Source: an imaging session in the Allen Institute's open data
# Deep in mouse visual cortex, flashing pictures rouse slow cells at rest, while running amplifies their neighbours

Half a millimetre below the surface of one mouse's primary visual cortex, about one excitatory neuron in six seemed to take little part in seeing. These cells had slow, lingering calcium signals, followed a film poorly and carried little sign of which way a grating moved. Yet they became strongly active together when two things coincided: pictures were flashing about three times a second, and the mouse had settled into rest. When she ran, they subsided and their neighbours grew louder.

Mixed among them was a second group, which answered small flashed spots far more steadily than gratings or the film. Which cells were active in this small block of tissue thus depended heavily on the kind of stimulus and on the state of the animal.

## The tissue and the experiment

The cells lay 434 to 498 µm deep, which in the mouse usually means upper layer 5. Layer 5 is a main output of the cortex. Its pyramidal neurons gather input from the layers above and from the thalamus, and project to other cortical areas, the striatum and the midbrain. Here the layer is inferred from depth alone, and no cell's target is known.

The mouse, a female of six and a half months, made the calcium indicator GCaMP6s in her excitatory neurons. A two-photon microscope scanned six planes, 16 µm apart, six times a second for an hour, as part of the Allen Institute's V1 Deep Dive. The deepest plane gave no usable cells. The other five held 315 outlines but only about 191 distinct neurons, because 76 neurons showed up in more than one plane. Each is counted once.

The mouse was head-fixed, had no task and ran for 14% of the time. She saw drifting gratings, either across the full screen or in a 30° patch, and a 30-second film repeated 30 times. She also saw two kinds of flashed stimulus that changed every 0.32 seconds: natural pictures, and a scatter of black and white spots, each nominally about 9° wide. Five minutes of grey screen provide the baseline.

Signals are given as a percentage of a cell's total fluorescence, after removing the glow of the surrounding mesh of axons and dendrites, the neuropil. Background light dominates at this depth, so a sustained change of a few percent is large. Responses in the tissue began about a tenth of a second after a grating appeared. Most cells were visually responsive, and 165 followed the film to some degree.

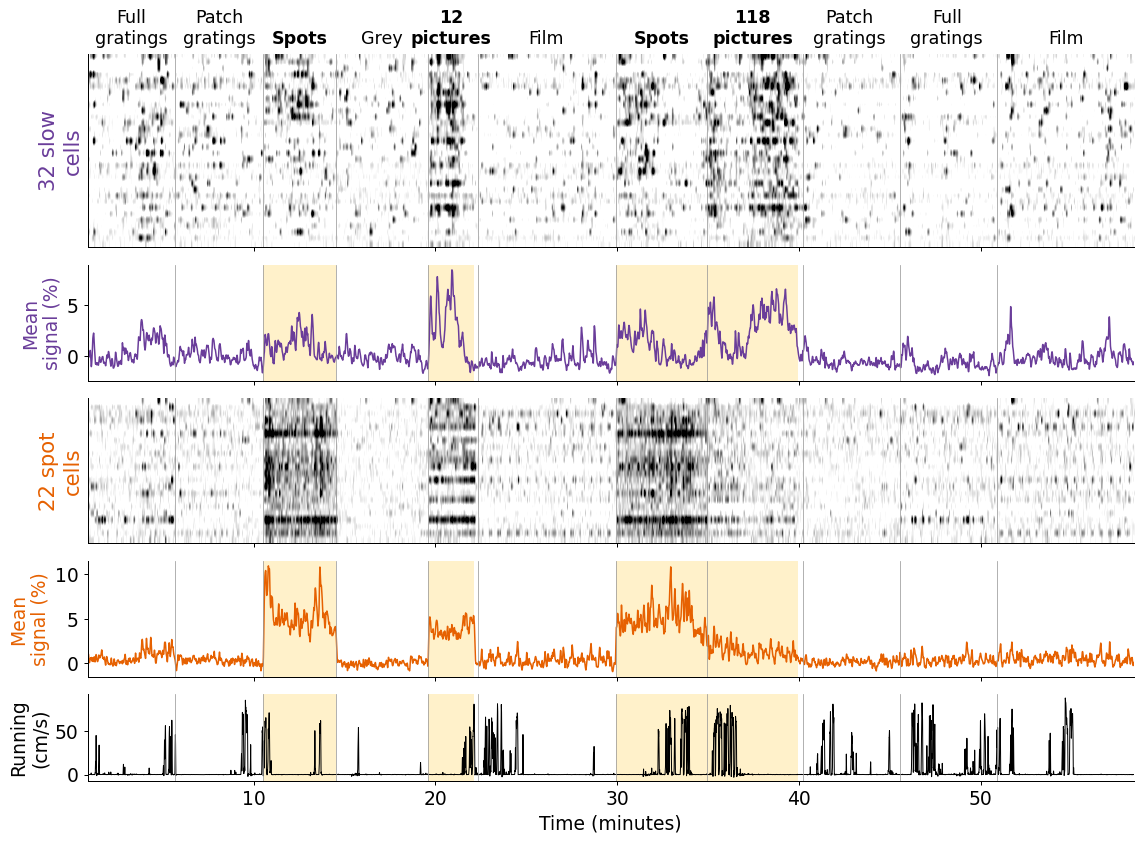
*The whole hour. Each row in the grey panels is a cell, darker when active. Yellow marks flashed stimuli. Within the yellow periods, slow cells are mostly active away from bouts of running, and spot cells peak during them.*

## 1. One cell in six is slow and says little about the image

In most cells, a fluctuation in the signal persisted for about 2.1 seconds. In 32 cells it lasted more than 3.5 seconds, typically 5.1. I will call these slow cells and the other 159 fast cells, although the slow ones form the tail of a distribution and the boundary is a convenience. Slowness was a stable trait. Cells that were slow during gratings, film and grey were also slow during flashes (typically 5.9 seconds). They mingled with the others, though more often in the upper planes, and had cell bodies of the same size.

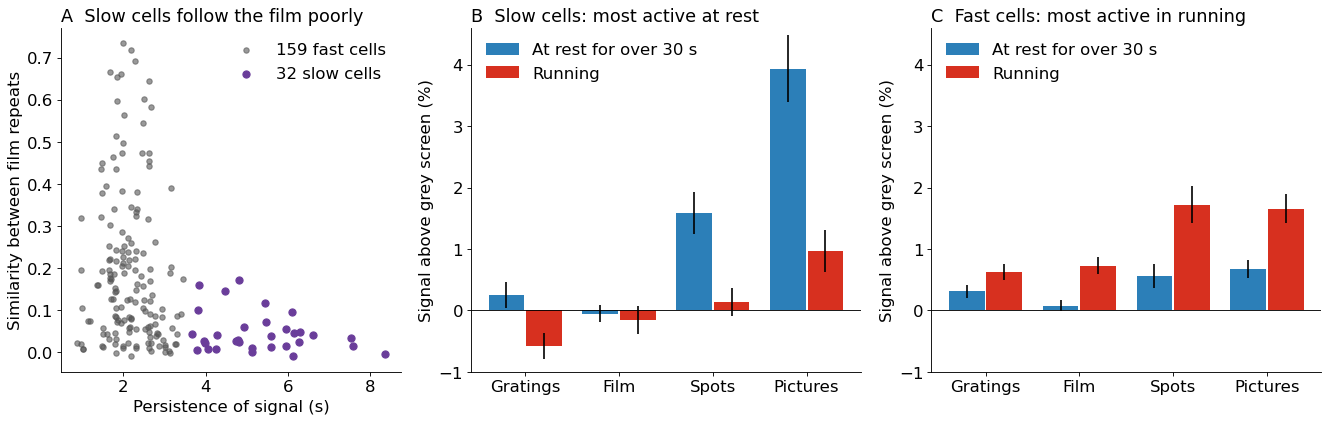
*A: each dot is a cell. B and C: mean activity of each group, with standard errors across cells.*

Slow cells were poor witnesses to the screen. The correlation between their responses to repeats of the film was typically 0.03, against about 0.13 in as many fast cells with equally strong signals. Six slow cells were tuned to gratings, against 20 of those matched cells. Together, the slow cells identified which second of the film was playing 11% of the time, where the matched cells reached about 40% and chance is 3%. For grating direction they were little better than chance.

A sluggish signal is not enough to explain this. Fast cells kept their reliability when their signals were artificially smeared over four seconds. Most of what slow cells do is simply not timed by the content of the image. They were not blind, since 22 of them followed the film weakly, but other influences dominated. Their fluctuations were partly shared. During flashes with the mouse still, well-separated slow cells correlated at 0.11, against 0.03 for matched fast cells. A common input reflecting brain state is the likely source.

## 2. Slow cells come on when flashes meet rest

Once the mouse had gone 30 seconds without running, flashed pictures held the slow cells 3.9% above their grey-screen level. During running, the same stimuli gave 1.0%. Of the 32 cells, 28 were more active at rest. Fast cells went the opposite way, from 0.7% at rest to 1.7% during running. The slow cells were identified without using the flashed periods, so the contrast is not built into their definition.

Rest alone did little. In a resting mouse, slow cells averaged 1.6% during spots, under 0.3% during gratings and nothing during the film. When the first pictures began, with the mouse already at rest, they climbed to about 6% within eight seconds. Stopping a run did not release them at once. After the one spell of running that ended amid pictures, they averaged only 0.8% between 5 and 30 seconds and came back at about 40 seconds. During spots the wait was nearer a minute. They therefore seem to follow a slow decline in arousal more than the movement of the legs.

The preference for rest appeared in all four flashed periods, and was unlikely to be a chance alignment of slow fluctuations (p about 0.001). Running came late in one picture period and early in the other, which argues against fatigue or drift. The effect during pictures shrank but remained with no neuropil correction at all (6.5% against 4.6%). In the first spot period it depended on that correction. Slow cells also had occasional shared episodes during gratings and film, so flashes favour their activity without being required.

Other work suggests a mechanism. The visual cortex of immobile mice produces bouts of a 3–6 Hz rhythm that vanishes with movement. Visual stimulation blocks it, but the end of a stimulus often sets it off (Senzai and colleagues, Neuron, 2019). Pictures replaced at 3.2 Hz might repeatedly trigger this rhythm, and slow cells might be those it drives into bursts. The neuropil did ripple in step with the flashes more strongly at rest than during running, in all four periods. This remains a guess, because the ripple tracked the slow cells only loosely and could be an ordinary visual response.

There is also a less attractive reading. Neurons overloaded with indicator accumulate it in the nucleus and respond abnormally (Geng and colleagues, eLife, 2022). Some related mouse lines show epileptiform activity (Steinmetz and colleagues, eNeuro, 2017). The slow cells were somewhat brighter at baseline and often looked filled in. Their centres were not significantly more filled than those of matched fast cells, but the images are too blurred to settle the matter. Whether they are a natural cell type or neurons altered by the indicator is open.

## 3. A second group favours small flashed spots

In the first half of the session, 22 cells were consistently more active during spots than during gratings, film or grey. Only one was also a slow cell. In the second half, all 22 again preferred spots to gratings and film. They averaged about 5% during spots, and 0.5% or less during the film and either size of grating. The preference held when the mouse was still, and running raised their response to spots from 4.5% to 7.9%.

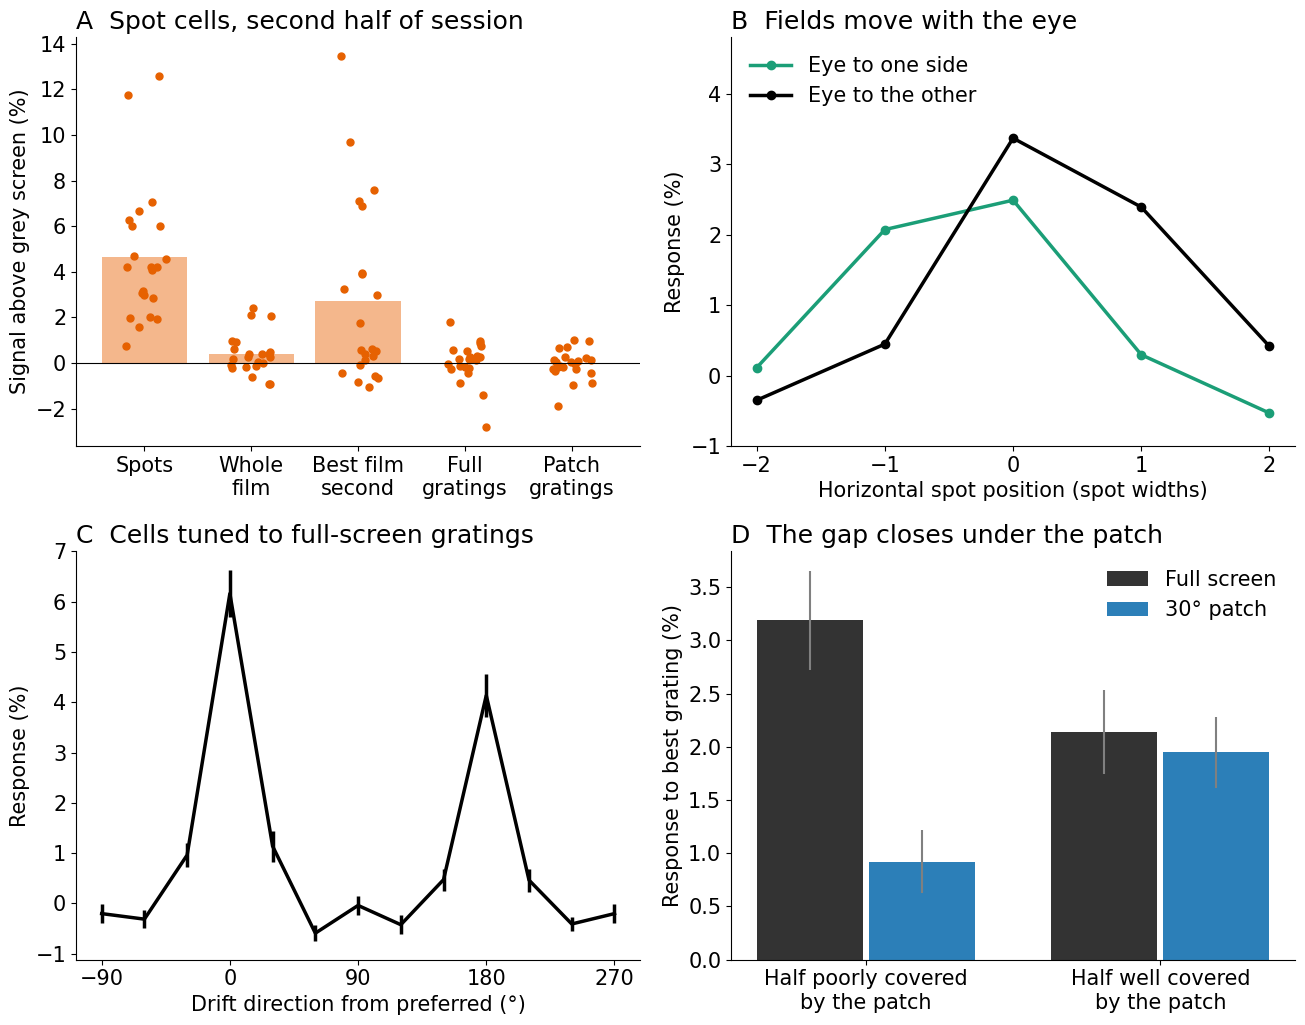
*A: each dot is a spot cell, measured in periods not used to identify it. B: the average receptive field at two eye positions. C: average tuning. D: all cells, split by position in the imaged field. Error bars are standard errors across cells.*

The most extreme cell stayed 13% above baseline through both spot periods and averaged under 1% for gratings, film and pictures. For the group, the preference was not exclusive. Fifteen cells responded at particular moments of the film, and the group reached 2.7% at each cell's best second and 1.4% for its best full-screen grating. It averaged 3.8% during a repeating set of 12 pictures, though only 1.4% during a set of 118.

Seventeen of the 22 had a mappable receptive field, the patch of screen where a spot excites the cell. Only 27 of the other 169 cells did. Fields were compact, typically two spot positions, and about equally often preferred white (21 cells) or black (23). They looked stretched horizontally, but at least part of that came from the eye. As it moved from side to side, the fields shifted by 0.7 of a spot width.

Spots landing in or beside a spot cell's field explained only a little over half of its sustained activity. The remainder could come from weak input over a wider area, or from a general response to flicker. One plausible account is that these cells receive brief excitation from local changes in brightness, which adapts or is overtaken by inhibition when stimulation is large and continuous. Size and timing were not varied separately, so either could be the key.

## 4. Cells favour an orientation, and a small grating drives mainly those it covers

Full-screen gratings revealed 79 clearly tuned cells and the patch only 19. With weaker tuning included, the counts were 107 and 54. The 79 cells responded by 6.0% to their preferred full-screen grating, and cared more about orientation than direction. The opposite drift still gave 4.2%, and the perpendicular grating gave nothing.

The advantage of the full screen looks surprising. Most neurons in mouse visual cortex respond less when a grating extends far beyond their receptive field, an effect called surround suppression (Ayaz and colleagues, Current Biology, 2013). But the cortex holds a map of the screen, and the patch was off-centre for this piece of it, driving the neuropil more on one side of the imaged field than the other.

That placement explains much of the gap. In the poorly covered half, cells responded by 3.2% to their best full-screen grating and by 0.9% to their best patch. In the better-covered half the two were nearly equal, at 2.1% and 1.9%, although tuned cells remained somewhat commoner with the full screen (47 against 33, including weak tuning).

Averaged over all directions, the better-covered cells even preferred the patch, by 0.3% to 0.1%. So did the neuropil around them, by 1.6% to 1.1%. This fits some surround suppression, though one imperfectly placed patch and a moving eye cannot give its strength.

## 5. Running multiplies what a cell is already doing

Across the hour, running raised the activity of 85 cells and lowered that of 25. None of the 85 was a slow cell, whereas 12 of the 25 were. The number of suppressed cells is the less certain figure, and halves with a milder neuropil correction.

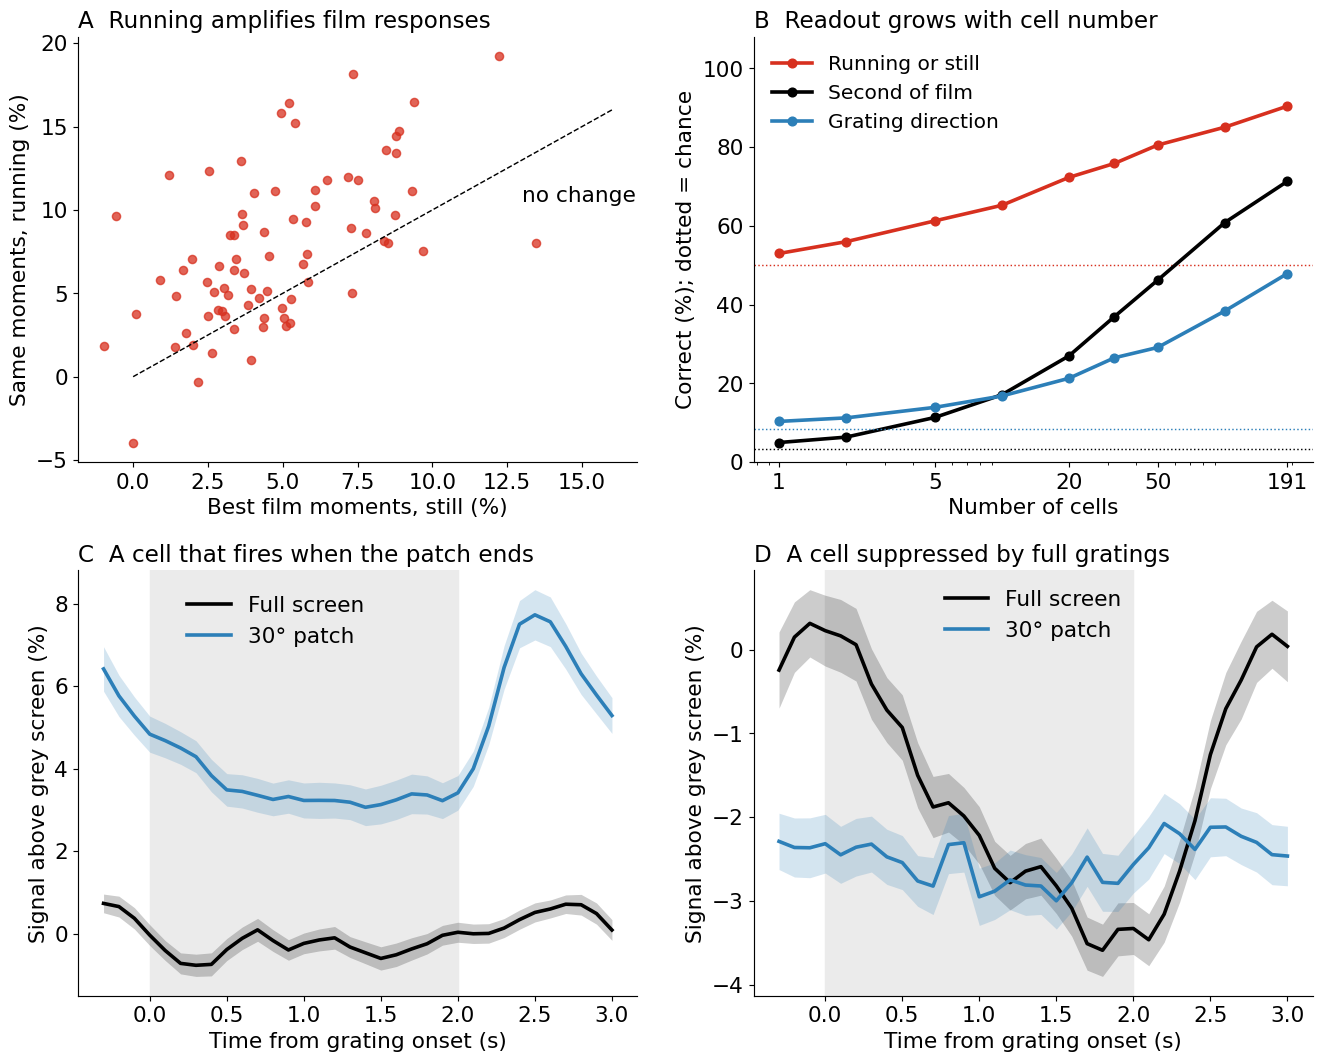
*A: each dot is a cell that followed the film reliably, at its best moments only. B: accuracy on held-out data, using randomly chosen cells. C and D: two unusual cells, with the grating period shaded.*

The film allows the same scenes to be compared in both states. Among the 80 cells that followed it most reliably, running enlarged the response across the whole film in 70. The typical gain was 1.7-fold, and the middle half of cells lay between 1.3 and 2.1. At each cell's best moments, the signal rose on average from 4.8% to 7.7%. In the least effective half of the film it rose by only 0.3 percentage points. Running thus scaled the response and added little on its own.

It follows that the cells lifted by running should change with the stimulus, and they did. The pattern of running effects across cells correlated at about 0.6 between two periods with the same kind of stimulus, and about 0.3 between different kinds. Vertical movement of the brain is an unlikely cause, since upper and lower views of the same neuron changed alike (correlation 0.84).

Other work links this gain to neuromodulation and to changes in local inhibition, which themselves depend on the visual context (Pakan and colleagues, eLife, 2016). The pupil and eyelids opened wider during running, so this session cannot separate locomotion from arousal or a better view. Compared only with still moments when the pupil was visible, the gain was 1.4-fold.

## 6. Reading the scene takes dozens of cells

From one second of activity, 20 randomly chosen cells identified the current second of the film 27% of the time. Fifty cells reached 46%, and all 191 reached 71%, or 91% if an error of one second is allowed. The information was unevenly spread, and the ten best cells did as well as 50 random ones. It was also stable. A readout learned from one showing of the film scored 66% on the other, about half an hour away.

The neuropil around the cells scored 60% by itself, so much of this information is present throughout the local tissue. Running, despite its large gain, improved the cells' score only from 69% to 76%.

Grating direction, one of 12, was read correctly on 48% of full-screen trials and 29% of patch trials, rising to 64% and 48% with allowance for signal lingering from the previous grating. Whether the mouse was running could be read with 72% accuracy from 20 cells and 90% from all of them, where chance is 50%. None of these curves had levelled off. With signals this faint, they probably overstate how many cells a downstream neuron would need.

## 7. Three unusual cells

One cell fired when the grating patch disappeared. Its signal jumped by 3.9% within a second of the patch ending, equally in both halves of the session, but by only 0.8% when a full-screen grating ended. It was also the most reliable film cell in the population, with a correlation of 0.73 between repeats. Rebound from local inhibition, itself damped by large stimuli, could make such a detector of small things vanishing.

A second cell was most active in front of a blank screen. Full-screen gratings lowered its signal on 76% of trials, and it recovered within the one-second gap between them. During patch gratings it stayed low even in the gaps, and spots held it more than 4% below baseline for minutes. It probably fires steadily on its own and receives broadly tuned visual inhibition.

A third would pass for a running detector in most experiments. Running raised it from 0.7% to 9.8% during pictures, and raised it strongly during gratings too. During spots, 81 seconds of running did nothing: it stayed about 2% below baseline in both states. The spots apparently either withheld the drive that running amplifies or inhibited the cell outright.

## What this session supports

This is one hour in one mouse, and the visible cells are likely to be the brightest and most active ones. The film's gain rests on under two minutes of running. The recruitment of slow cells rests on four flashed periods, with just one spell of running in each picture period. At rest the eye was narrower and poorly tracked, especially late in the second picture period, when responses to individual pictures also faded. Drowsiness and partial lid closure may therefore have contributed, although slow cells were just as active when the eye was visible.

Within those limits, a resting animal's deep cortex was not just a quieter version of a running one's. Under flashing pictures, slow cells supplied about half of the added signal while saying little about what was shown. They identified which of 12 pictures was on screen 12% of the time, where chance is 8%, while the many fast cells still managed 41%. Electrical recording from slow cells, with flashes at several rates, would show whether a cortical rhythm is responsible.

